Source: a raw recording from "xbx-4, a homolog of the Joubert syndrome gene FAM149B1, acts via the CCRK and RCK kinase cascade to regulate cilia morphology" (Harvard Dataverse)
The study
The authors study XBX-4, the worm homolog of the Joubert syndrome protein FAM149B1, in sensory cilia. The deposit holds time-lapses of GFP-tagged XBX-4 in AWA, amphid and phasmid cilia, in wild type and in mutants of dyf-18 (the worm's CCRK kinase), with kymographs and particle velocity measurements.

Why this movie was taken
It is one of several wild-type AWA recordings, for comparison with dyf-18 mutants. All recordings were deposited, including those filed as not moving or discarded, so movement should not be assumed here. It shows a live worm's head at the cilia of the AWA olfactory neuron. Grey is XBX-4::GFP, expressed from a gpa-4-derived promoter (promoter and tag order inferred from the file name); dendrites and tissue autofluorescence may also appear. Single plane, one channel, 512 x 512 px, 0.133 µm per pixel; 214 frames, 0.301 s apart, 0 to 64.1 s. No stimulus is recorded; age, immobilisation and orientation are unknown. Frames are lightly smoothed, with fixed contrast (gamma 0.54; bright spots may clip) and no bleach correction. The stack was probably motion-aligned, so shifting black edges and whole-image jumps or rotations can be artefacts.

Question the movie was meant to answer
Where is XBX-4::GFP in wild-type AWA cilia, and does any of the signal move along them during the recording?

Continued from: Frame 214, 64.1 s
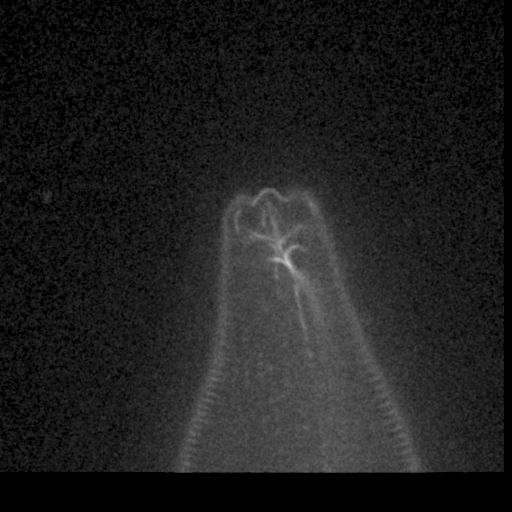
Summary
Each AWA neuron ends at the nose in a branched cilium whose trunk carries IFT in other work (PMC11593760). Throughout the recording, XBX-4::GFP marks one bright probable AWA trunk, a curled branch and finer processes near the mouth. A fainter strand of about 9 µm ends posteriorly in a bead. The clearest changes are the worm's own. The nose retracts about 3.5 µm between 1.2 and 3.3 s, about 3 µm by 27.7 s and about 2.5 µm by 62.3 s, with smaller advances and sideways bends between, and ends about 5 µm behind its starting position relative to outside debris. Head-muscle activity is probable, though slippage is possible. The cilia travel with the nose: the bead shifts up to about a micrometre with the bends, yet finishes within about 0.3 µm of where it began. Branches fade and return as the head tilts. The proximal trunk is already more than a quarter fainter by 6 s, falls to about a quarter of its starting signal by the end, and broadens as it fades. A nearly still wild-type head from the same set keeps over half of its trunk signal for as long, so bleaching and loss of focus both contribute here.

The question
The movie answers the question partly. XBX-4::GFP lies along the probable AWA trunk and in its distal branches, best seen at 0.0, 11.1 and 54.2 s. The promoter is inferred and some central lines may be mouth-lining autofluorescence, so cell identity and branch extent are less certain than the trunk signal.

Movement was not detected. Followed in every frame relative to the bead, the strand shows only stationary features: the bead, and a brighter stretch that ends about 3.7 µm ahead of it throughout. A single particle half as bright as the strand, crossing it at IFT speed in either direction, should have stood out there; weaker ones would not. The trunk is a poorer test. It clips distally for the first 30 s, its signal is continuous, and its proximal part, the stretch where IFT has been scored in AWA (PMC11593760), is mostly out of focus. This does not show that XBX-4 is immobile.

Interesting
1. The strand and bead could be the second AWA cilium with XBX-4 at its base, or a cilium of another neuron such as ASI, where the full gpa-4 promoter is active (PMC8377519); shortened versions of it are used to label AWA (PMC9391949). The bead is confidently a fixed structure; its identity is a guess. The fixed step in XBX-4 signal 3.7 µm ahead of it could mark a change in the axoneme or only in depth. By electron microscopy, AWA's ordered microtubule ring lasts just 1.2 µm past the transition zone before it breaks up (PMC3965213), so the step does not match that point. AWA-specific membrane and transition-zone markers in a z-stack would separate these.

2. XBX-4 appears concentrated where the trunk gives rise to branches. Another wild-type head from the set, which hardly moves, shows the same distal peak, so focus drift alone is an unlikely cause. It could be retained there, perhaps near microtubule ends, although overlapping processes or a thicker trunk could produce the same peak. Confidence is moderate. Volume imaging normalised to a membrane marker, with tubulin labelled, would test enrichment; FRAP would test retention.

3. The bead keeps its distance from the nose to within about a micrometre while the nose retracts about 5 µm, so the cilia are probably anchored to the nose tip. AWA branches lie enclosed in amphid sheath glia within the lips (PMC3965213), which makes glia and cuticle plausible anchors. Confidence is moderate, because alignment follows the nose. Unaligned volumes with glial and dendrite markers could show where the tissue shortens.

